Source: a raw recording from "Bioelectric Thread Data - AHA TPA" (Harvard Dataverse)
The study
The authors make fibrin threads seeded with human iPSC-derived cardiomyocytes (WTC-GCaMP6f line), meant to carry excitation between pieces of heart tissue. The collection maps threads between engineered tissues, alone under pacing, and sutured into a perfused rat heart.

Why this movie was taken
One thread (crossbar) bridges two linear engineered heart tissues (upright bars), day 2 of coupling. The left tissue is stimulated at 0.5 Hz: 4 trigger pulses, at about 0.29, 2.29, 4.29 and 6.29 s; a pulse does not imply a response. Left panel: raw fluorescence, grey, voltage dye di-4-ANEPPS, gamma 0.7. Right panel: -dF/F, 0-5%, black-purple-orange-pale yellow; the dye dims on depolarisation, so bright = depolarised. The whole recording, 0-8.18 s, is 409 frames of 20 ms, each averaged from 1 ms frames, so faster timing is lost. The change is taken against a running 2 s resting baseline, lightly smoothed and damped in dim areas. Motion is not corrected: flicker at edges and texture may be movement, and glow beside tissue scattered light. Use of a contraction blocker is not recorded; pixel size is unknown.

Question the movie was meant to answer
When the left tissue is stimulated, where and when does the voltage signal change in the two tissues and the thread?

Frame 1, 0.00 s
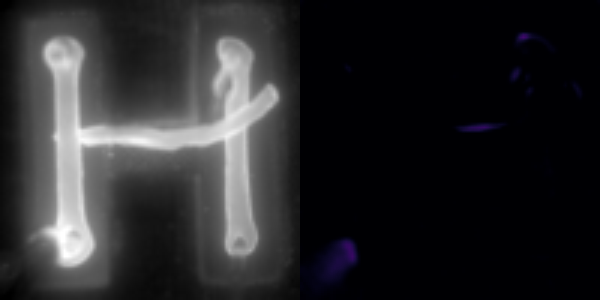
Three pieces of engineered human heart muscle lie at electrical rest before the first trigger pulse: two linear tissues and a fibrin thread of iPSC-derived cardiomyocytes that abuts the left tissue near mid-length, crosses the right one in its upper half and ends in a free tip beyond it. In cardiomyocytes generally, a stimulus that reaches threshold opens sodium channels, and the depolarisation passes between cells through gap junctions, with calcium current sustaining the plateau and potassium currents restoring rest. For the thread to carry this, its cells must be coupled to one another and to each tissue; after two days of contact, touching does not prove that such junctions exist. Pacing the left tissue tests both junctions in turn: left tissue into thread, then thread into right tissue.

The voltage dye reports almost no depolarisation along either tissue or most of the thread. The weak signal sits in slivers along the thread's upper margin and around the right tissue's upper end, and in a patch beside the left tissue's lower end, where a blurred object may be the stimulating electrode. Those places suggest slight movement or baseline error rather than action potentials, though residual local activity cannot be excluded from one frame.

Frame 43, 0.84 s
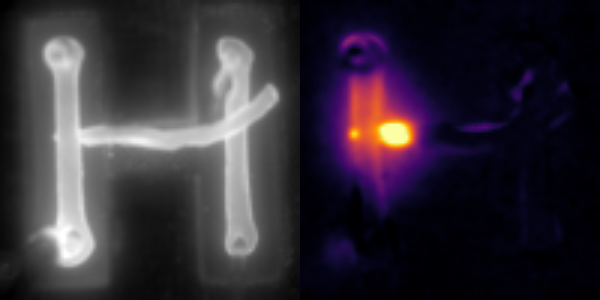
The left tissue answers the first pulse with an action potential that travels its whole length, and the thread's near end now appears to fire too. Depolarisation starts at the lower end by 0.42 s, supporting the electrode's placement there. It climbs to just below the thread by 0.56 s, passes it by 0.70 s, and nears the upper end by 0.84 s, while the lower cells have largely repolarised. This directed wave fits cell-to-cell spread through gap junctions, with slow conduction.

The thread's first segment brightens strongly only after the adjoining tissue has depolarised. At 0.70 s it showed paired bright and dark margins, as if tugged by contraction; now its full width is bright, which favours a delayed action potential crossing the junction, although movement could inflate its size. A matching spot on the tissue's far side suggests that the thread crosses this tissue rather than merely abutting it. The rest of the thread and the right tissue show no clear depolarisation.

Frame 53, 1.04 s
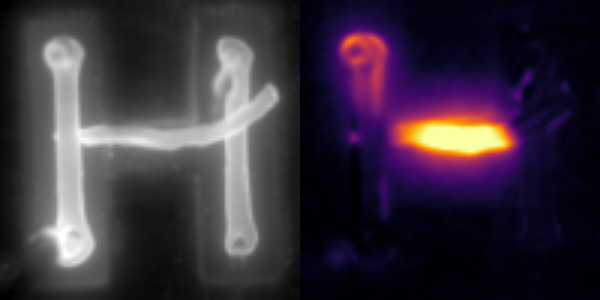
The thread is now conducting the action potential toward the right tissue. Its depolarised front leaves the first segment and advances steadily through the bridge, stopping just short of the right tissue at 1.04 s. Behind it, the thread's near end starts to dim from about 0.98 s, so the cells excited first are repolarising first. A full-width front with an ordered recovery behind it is hard to explain by movement and strengthens the case for delayed excitation across the left junction. Gap-junction coupling between thread cells is the likely route, with each depolarised cell bringing the next to threshold.

In the left tissue the wave reaches the upper end by about 0.94 s; recovery follows upward, and by 1.04 s the signal remains mainly above the thread. The thread's larger dye change need not mean larger action potentials, since dye loading and background light differ. The right tissue shows only its earlier faint slivers, so the second junction is still untested.

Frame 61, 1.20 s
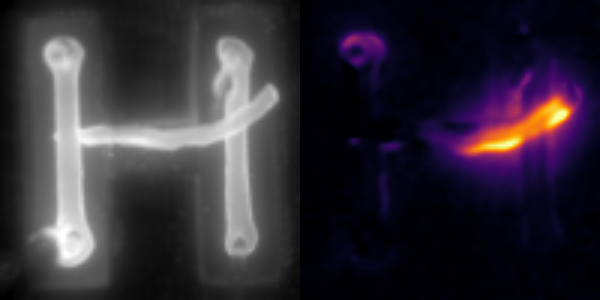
The thread carries its action potential over the right tissue and almost to its free tip, but the right tissue has not clearly fired. The front reaches this tissue's near edge at about 1.06-1.10 s, is partway across by 1.14 s and is in the free end by 1.18-1.20 s. Recovery follows in the same order, leaving most of the near half of the bridge repolarised. The bright strip lingering along the thread's lower margin may partly reflect movement.

The thread dims where it overlies the right tissue and brightens again beyond it, probably because fluorescence from resting tissue underneath dilutes its voltage signal. Electrical loading by that tissue could also contribute. Only faint streaks extend below the crossing, with a weak glow beside the tissue above it; scattered light or motion could explain both. A thin source feeding a larger muscle may need time to bring it to threshold, so delayed capture and failure both remain possible.

The left tissue's upper end has nearly recovered.

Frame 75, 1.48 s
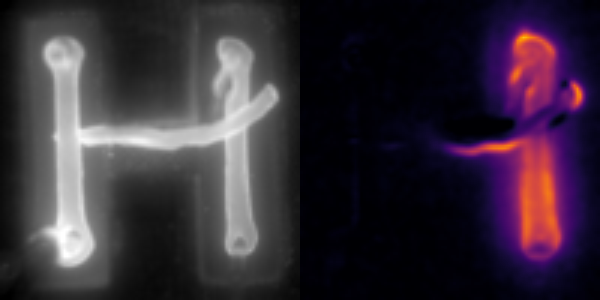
The right tissue has now fired, so the first pulse has excited all three pieces in sequence, about 1 s after the trigger. Its action potential shows by 1.26-1.28 s on both sides of the thread crossing, then spreads both ways, nearing the upper end by about 1.38 s and the lower end by 1.48 s. That origin points to electrical transfer at the second junction; a coincidental spontaneous beat is less likely, and later pulses can test it. The thread's front passed mid-crossing at about 1.13 s, and muscle at its borders fired roughly 0.1 s later. Tracing the spread in the two arms back to mid-crossing puts its start near 1.17 s, so the transfer itself may take only about 0.05 s; the rest is probably conduction through muscle under and beside the thread.

The thread itself has largely repolarised, the free end last. The bright strip on its lower margin persists beside a dark upper margin, and a rim remains at the tip. This pattern fits contraction shifting the bridge upward and drawing the tip inward, rather than prolonged depolarisation. The left tissue is back at rest.

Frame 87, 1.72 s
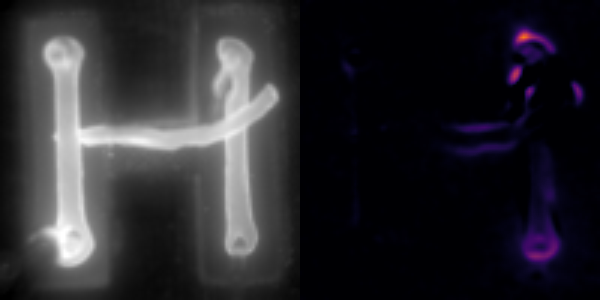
The right tissue is repolarising in the order it was excited, which strengthens the case that its action potential began at the thread crossing. Cells beside the crossing lose their signal first, by about 1.60 s, and recovery then sweeps down the lower arm, leaving only a faint ring at its end at 1.72 s. Above the crossing, most of the short upper arm recovers by 1.64 s. Near the crossing, depolarisation lasted roughly 0.3 s; potassium currents overtaking a waning calcium current probably ended it.

Movement appears to outlast the electrical event. Bright patches persist on the upper arm's edges and the thread's free tip while adjoining muscle is dark. Along the bridge, the lower strip fades as the dark upper margin gives way to a thin bright one, consistent with the thread sliding back as the muscle relaxes. Similar slivers were present at the start, so slow relaxation or baseline error may explain both. The left tissue stays at rest, with no sign of excitation returning through the thread.

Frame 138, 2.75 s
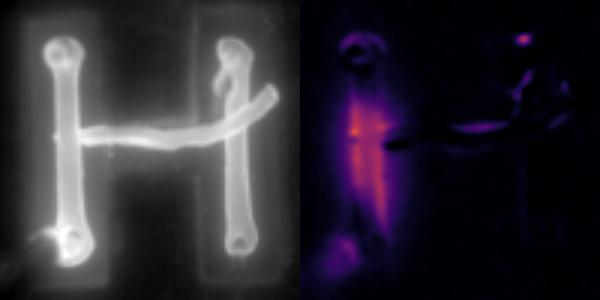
The left tissue has rested, recovered its excitability and answered the second pulse with another upward-travelling action potential. Its lower end depolarises by 2.41 s, and the wave is just below the thread by 2.57 s and past it by 2.75 s, when only the lowest third has largely repolarised, the outer margin ahead of the thread-facing one. These delays from the trigger nearly match the first beat, which supports paced capture over a spontaneous beat. Full recovery of sodium channels during the roughly 2 s cycle probably allows this repeatability.

The thread has not clearly fired. Its near end shows bright and dark margins, as if tugged by the contracting muscle, and the weak ring at the left tissue's upper end, ahead of the main wave, is probably movement too.

The right tissue was essentially at rest by about 2.07 s. The slivers on the thread and beside the upper arm then stay nearly constant, favouring baseline error over slow relaxation. A spot at the upper tip instead brightens slowly from about 2.4 s, in step with no beat, so it is probably not excitation. The patch near the electrode is faintly present before the pulse and outlasts local recovery, so it is probably not muscle excitation.

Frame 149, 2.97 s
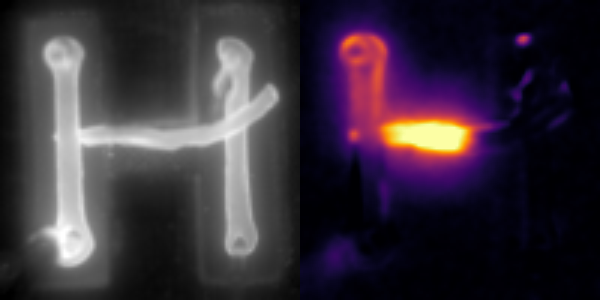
The left junction has now passed a second action potential into the thread, which favours a repeatable electrical connection over a coincidental thread beat. Thread cells beside the left tissue begin to depolarise at 2.79 s and fire across their full width by 2.83 s, shortly after the muscle wave passes them and close to the first beat's delay from its trigger. The signal overrides the dark margin seen during the earlier tug, so movement alone cannot explain it. The front then advances steadily, crossing more than half the bridge by 2.97 s, probably as each cell charges the next through gap junctions. The near end is just starting to dim.

The far-side spot brightens and fades with this near end, supporting a thread that crosses the left tissue.

In the left tissue, depolarisation fills the upper end by 2.93 s, distinct from the earlier weak ring, while cells below the thread repolarise. The right tissue remains at rest, with its constant slivers and the spot at its upper tip, which keeps brightening slowly without spreading.

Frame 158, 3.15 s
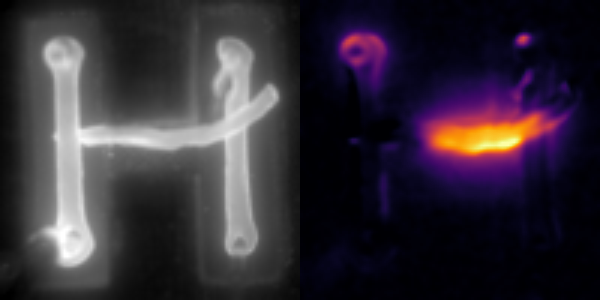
The thread has delivered a second action potential to the right tissue on the same schedule as the first, which supports stable conduction along the bridge. Its front reaches that tissue's near edge by about 3.09 s, is partway across at 3.13 s and heads into the free end at 3.15 s, dimmer over the muscle as before. Recovery follows from the left junction. Cells there stay depolarised for only about 0.2 s, so the depolarised stretch is shorter than the thread and moves along it. Recovering sodium channels behind it probably keep the wave one-way.

As the bridge dims, its upper half fades before the lower margin, repeating the pattern attributed to contraction. The dark patch at the thread's near end may likewise be movement.

The left tissue's signal retreats to its upper end as cells above the thread repolarise. The right tissue shows only faint streaks below the crossing, so it has not clearly fired. The first beat also had a delay here.

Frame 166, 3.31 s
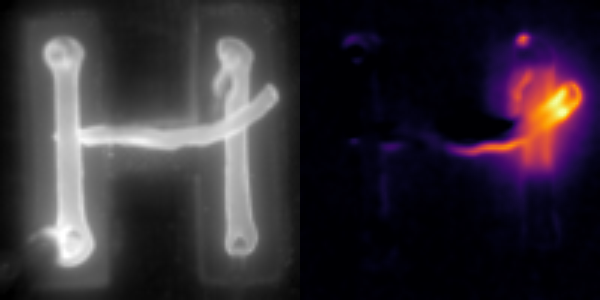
The right tissue has now fired a second time, about 1.0 s after the trigger, as on the first beat. This matching delay makes a coincidental spontaneous beat unlikely and favours electrical transfer from the thread. Its cells show only weak signal beside the thread through 3.25 s, then clearly depolarise on both sides of the crossing by 3.29 s, and the active zone lengthens up and down the tissue by 3.31 s. Muscle at the thread's borders reaches half its response roughly 0.15 s after the front met the near edge. More than a third of that interval passes before the front reaches mid-crossing, at about 3.14 s, and some is spread through muscle beneath the thread, so any hold-up at the junction is probably brief.

The thread's wave fills the free end by about 3.25 s, and the overlying segment stays depolarised as the muscle fires, so it could supply current throughout. Behind it, the bridge's dark upper margin grows while a thin lower strip remains, repeating the probable contraction shift. The left tissue's upper end has almost repolarised. The right tissue's upper end has not yet fired.

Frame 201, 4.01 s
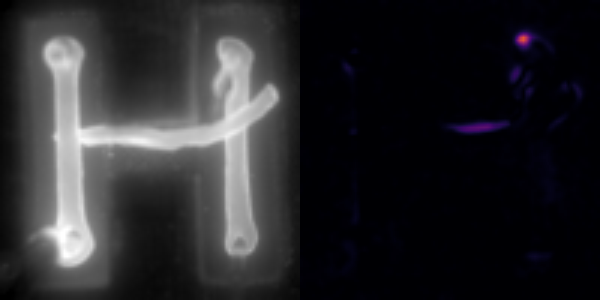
The right tissue completes its second action potential and returns to rest, with the same order of spread and recovery as on the first beat. Depolarisation reaches the upper end and most of the lower arm by 3.43 s and fills the lower end by 3.55 s. Cells near the crossing then recover first, and by 3.77 s only a faint rim remains below. This repeated sequence supports entry at the crossing.

The thread segment over this tissue has largely recovered by 3.43 s while neighbouring muscle is still depolarised, yet no full-width wave runs back along the bridge. The thread cells, having just fired, were probably still refractory, which would prevent an echo beat.

The bridge's lower strip fades in place as an upper one returns, again favouring mechanical relaxation over prolonged depolarisation. The spot at the right tissue's upper tip brightens further as the wave passes but outlasts it. The raw light there had already fallen by about 8% before the wave arrived, more than twice the change in firing muscle, so something dim probably lies over the tissue and adds to the voltage signal. The left tissue stays at rest before the third pulse.

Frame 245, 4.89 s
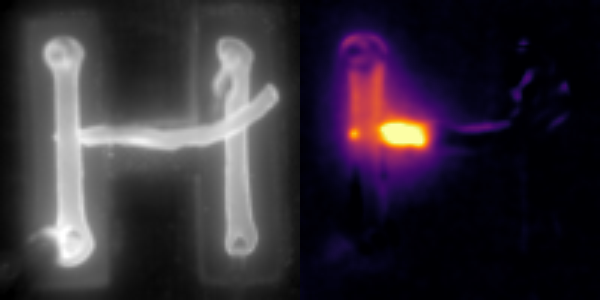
The left tissue has captured a third pulse and passed its action potential into the thread, reproducing the earlier timing. Its muscle is still quiet at 4.31 s, just after the trigger. Depolarisation then fills part of the lower end by 4.45 s, lies just below the thread by 4.59 s and is past it by 4.75 s. By 4.89 s it reaches the upper end as the lower cells recover, and the thread's first segment fires across its full width.

Contraction probably begins in the lower muscle and pulls the thread down before the wave reaches it: at 4.59 s the thread's near end and far-side spot both show bright upper and dark lower margins. This shared shift supports a thread that crosses the tissue.

The right tissue remains at rest. The spot at its upper tip faded slowly over nearly a second, and the raw light shows a small dark fleck that has begun to creep down the tissue's margin. It is therefore probably a drifting object, with no bearing on voltage or contraction.

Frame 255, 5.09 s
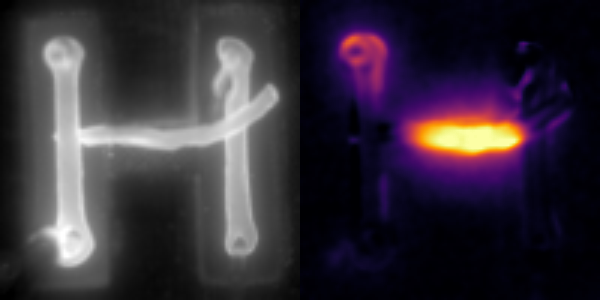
The thread carries a third action potential across the bridge, and its front meets the right tissue's near edge at 5.09 s, about 0.8 s after the trigger, as on both earlier beats. The front advances at a nearly even pace, with no obvious slowing before that tissue. This argues for uniform coupling along the bridge, so any delay in capturing the right tissue arises beyond its near edge.

Thread cells beside the left tissue begin recovering by 4.99 s and are dark at 5.09 s; the far-side spot fades with them. In the left tissue, the upper end fills by about 4.95 s, then recovery climbs past the thread and leaves depolarisation mainly at that end.

The right tissue has not clearly fired. From about 5.05 s, bright and dark streaks sharpen along its upper arm and the thread's free tip, probably because the contracting bridge tugs on them before excitation arrives. Mechanical pull may thus precede electrical capture there.

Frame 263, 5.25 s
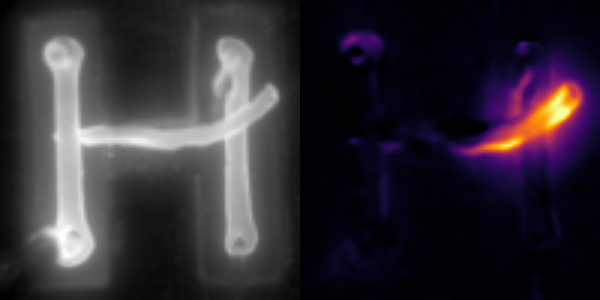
The thread carries its third action potential over the right tissue and into its free end, and muscle right beside the thread is just starting to respond. The front moves past the near edge from 5.11 s, is partway across by 5.15 s and fills most of the free end by 5.25 s. Thread cells over the muscle remain depolarised, so they can keep supplying current through whatever gap junctions exist there.

The lower arm away from the thread still shows only faint streaks at 5.25 s. Above the crossing, a small side flap and the adjoining upper arm brighten from about 5.19 s, reaching roughly half their earlier responses by 5.25 s. Over the same frames the nearby bridge loses almost half its signal and the glow in the empty gap fades slightly. Scatter from the bridge should have fallen too, so early local excitation is the likelier reading, though light from the free end and some motion may add to it.

Along the bridge, recovery sweeps rightward; the dark upper margin and remaining lower strip again suggest contraction. The left tissue's upper end has almost repolarised.

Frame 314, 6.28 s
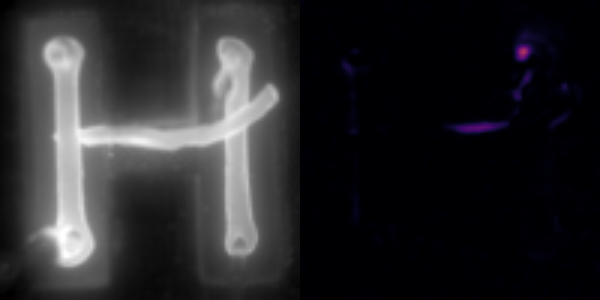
The right tissue has fired a third time and returned to rest, so each of the first three pulses has crossed both junctions. Muscle on both sides of the crossing is clearly depolarised by 5.29 s, 1.0 s after the trigger. By 5.41 s depolarisation fills its short upper arm and most of its lower arm, an extent and delay that match the second beat. The lower end fills by 5.59 s as cells near the crossing recover, and little signal remains below it by 5.77 s. This repeatability favours transfer from the thread over independent beating in the right tissue.

The overlying thread has mostly recovered by 5.41 s while the muscle beside it is still depolarised, and no wave returns to the left tissue. Refractory thread cells probably block an echo.

The bridge's lower strip gives way to an upper one that stays steady to 6.28 s, suggesting baseline error after movement. The late bright spot near the right tissue's upper end now lies farther down its margin than before, at the dark fleck in the raw light, which keeps creeping. It is therefore a drifting object, not local depolarisation.

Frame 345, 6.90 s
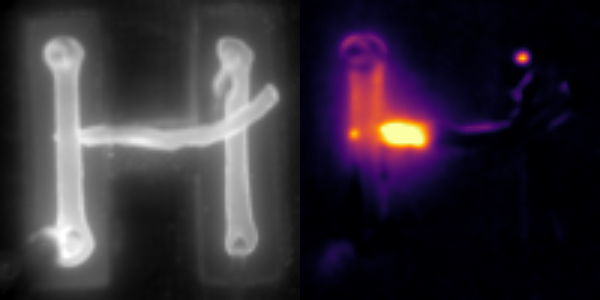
The left tissue captures the fourth pulse, and the left junction again passes its action potential into the thread. Within 0.1 s of the trigger, muscle depolarises weakly at two spots flanking the probable electrode, which may be one excited region partly masked by background light. By 6.48 s the wave leads along the tissue's outer margin, and by 6.70 s this side is recovering ahead of the margin facing the thread. The lead is about 0.1 s low in the tissue and was the same on earlier beats. That matching order suggests off-centre capture, though edge movement could exaggerate it.

The wave reaches the thread at about 6.70 s. Thread cells at the junction brighten by 6.80 s and fill roughly the first third of the bridge by 6.90 s, overriding the dark margin left by the earlier downward tug. The delay matches the third beat, so the junction shows no sign of fatigue.

The right tissue rests. The bright spot on its upper margin is still creeping downward with the dark fleck in the raw light, unaffected by the beat, so it is not excitation.

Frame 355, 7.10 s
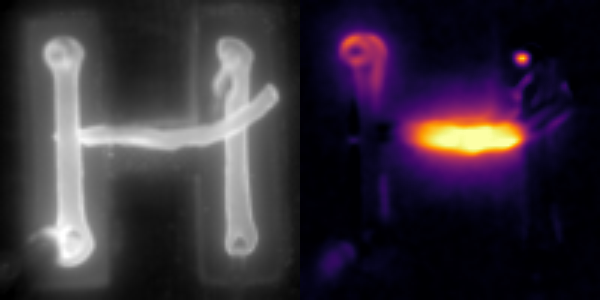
The thread conducts its fourth action potential across the bridge, and the front reaches the right tissue's near edge at 7.10 s, about 0.8 s after the trigger, as on earlier beats. Up to 7.06 s it advances almost evenly, consistent with continued gap-junction coupling. The last step looks shorter. Electrical loading by the larger muscle may slow the wave there, but dilution of the thread's signal over that tissue would look similar.

Thread cells beside the left tissue begin recovering by 7.00 s and are dark at 7.10 s, though movement may deepen that patch; the far-side spot fades with them. In the left tissue, depolarisation fills the upper end by 6.96 s, then recovery climbs past the thread. The outer margin again recovers ahead of the thread-facing one, which extends the off-centre pattern upward.

The right tissue has not clearly fired. Streaks along its upper arm and the free tip sharpen from 7.04 s, again suggesting mechanical pull before electrical capture.

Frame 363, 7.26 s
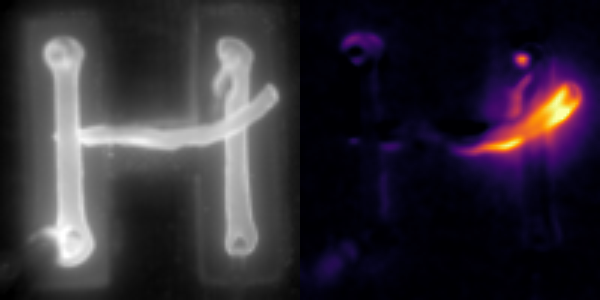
The thread carries its fourth action potential over the right tissue and into its free end, and muscle beside the crossing is again just starting to respond. The front is partway across by 7.16 s, enters the free end by 7.18-7.20 s and nears the tip by 7.26 s. It advances over the muscle at about 0.7 of its speed along the bridge and quickens again in the free end. Electrical loading by the muscle would do this without stopping the wave, though mixing with later light from the muscle beneath could mimic the slowing. Thread cells over the tissue stay depolarised and probably keep feeding it current. The lower arm away from the thread shows only faint streaks, as on the third beat.

The upper arm's side flap strengthens from 7.16 s together with the muscle next to it, while the adjacent bridge darkens. This repeats the third beat, so scattered light from that bridge segment is a weak explanation and early local excitation the likelier one, with some motion and scatter from the overlying thread.

Bridge cells recover toward the right tissue, with the dark upper margin and bright lower strip of probable contraction reappearing. The left tissue's upper end has almost repolarised.

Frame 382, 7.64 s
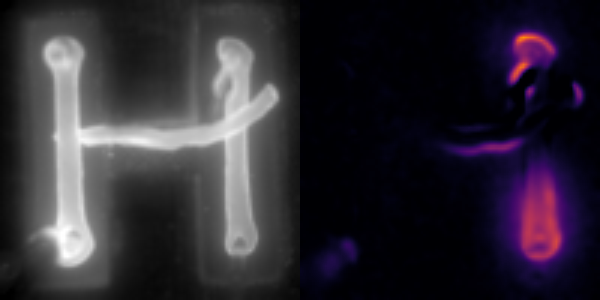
The right tissue has fired a fourth time, so all four pulses have crossed both junctions. Its muscle is clearly depolarised on both sides of the crossing by 7.30 s, about 1.0 s after the trigger, matching the earlier beats. From there excitation fills the short upper arm by 7.46 s and moves down the lower arm at a nearly even pace, reaching its end by 7.52 s. The lower arm conducts about as fast as the bridge, which suggests well-coupled muscle. Traced back, the spread starts at the crossing only about 0.03-0.06 s after the thread's front passed its middle, so capture adds little delay. Cells beside the crossing recover first and are dark at 7.64 s, after roughly 0.3 s, while the lower end remains depolarised.

The overlying thread largely recovers by 7.46 s, before the muscle beneath, and no wave returns along the bridge, again consistent with refractory thread cells.

The lower part of the side flap rises and falls with the adjoining muscle, which supports excitation as the cause of its early brightening. What persists at 7.64 s lies along the flap's upper edge, where movement and the drifting dark fleck now coincide.

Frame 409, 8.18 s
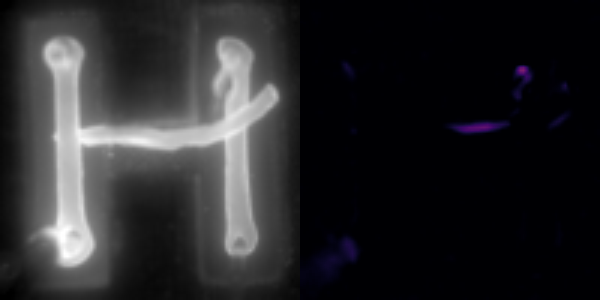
The right tissue completes its fourth action potential and returns to rest, so excitation has passed one-to-one from left tissue through thread to right tissue on every pulse. Recovery runs down the lower arm, leaving mainly the end depolarised at 7.74 s and only a thin outer rim by 7.82 s.

Matching crescents at the tissue's upper and lower ends then fade together by about 8.00 s. Contraction probably drew both ends inward, and relaxation let them return, so electrical recovery precedes mechanical recovery. The bright patch left where the side flap joins the upper arm shrinks to a spot at the drifting dark fleck, so it says nothing about the muscle. The bridge's upper strip holds steady from 7.82 s, suggesting movement followed by baseline error.

The left tissue stays at rest, with no echo through the thread. The repeated order and delays strongly support coupling at both junctions after two days, but gap junctions remain inferred, and conduction from right to left was not tested in this recording.

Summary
Two engineered heart tissues and the cardiomyocyte thread between them behave as a one-way relay on each of four beats. The stimulated left tissue fires at its lower end about 0.1 s after each pulse, and an action potential climbs it, passing the thread about 0.4 s after the pulse. Thread cells beside it then fire and carry a front across the bridge, reaching the right tissue about 0.8 s after the pulse (about 1.1, 3.09, 5.09 and 7.10 s). Muscle beside the crossing reaches half its response about 0.15 s later and is clearly depolarised by 1.28, 3.29, 5.29 and 7.30 s; the wave then spreads outward both ways. It recovers in the same order, and all three pieces are essentially at rest before the next pulse. Gap junctions probably carry the excitation, and refractory cells probably keep it one-way. Contraction also pulls on the thread, leaving edge signals that outlast the voltage change. A bright spot that creeps down the right tissue's upper margin follows a drifting dark fleck and is not excitation. By 8.18 s only such residual signals remain.

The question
The signal changes first in the left tissue from the stimulated end, then along the thread from left to right, then in the right tissue both ways from the crossing, about 1.0 s after each pulse. The movie answers clearly for this order and for one-to-one capture: see 0.84, 1.04, 1.20 and 1.48 s, repeated at 2.75-3.31, 4.89-5.41 and 6.90-7.64 s. It answers partly for fine timing at the crossing, where thread overlap, scattered light, movement and 20 ms averaging obscure the first local response. The beats repeat on one preparation. The junctions' molecular basis and, in this recording, right-to-left conduction were not tested.

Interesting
1. The thread's front slows to about 0.7 of its bridge speed over the right tissue and quickens again in the free end. Tracing the muscle's spread back to mid-crossing leaves only about 0.03-0.06 s for the transfer, so the second junction looks efficient after two days. A small source feeding a larger muscle can fail to excite it (PMC4217357), and such loading could explain the slowing, but mixed light from the muscle beneath could mimic it. The timing is well supported, the cause only moderately. Test with a gap-junction blocker, thinner threads, faster pacing and imaging from below.

2. Bridge cells near the crossing recover nearly 0.3 s before the muscle there, yet no echo returns (1.48, 3.43, 5.41 s). Weak reverse transfer is an unlikely reason: in other recordings of the same preparation the thread carries excitation from right to left, once spontaneously and repeatedly when that tissue is paced. Thread refractoriness outlasting the action potential is therefore my best guess. Apply paired stimuli to the right tissue and thread to measure refractory periods.

3. Movement signals sharpen on the right tissue's upper arm before it clearly fires (5.05 and 7.04 s). The contracting thread may pull on it, and stretch could lower its threshold. I am fairly sure of movement, unsure of any electrical effect. Repeat with blebbistatin and motion-corrected or ratiometric voltage imaging, and compare delays.

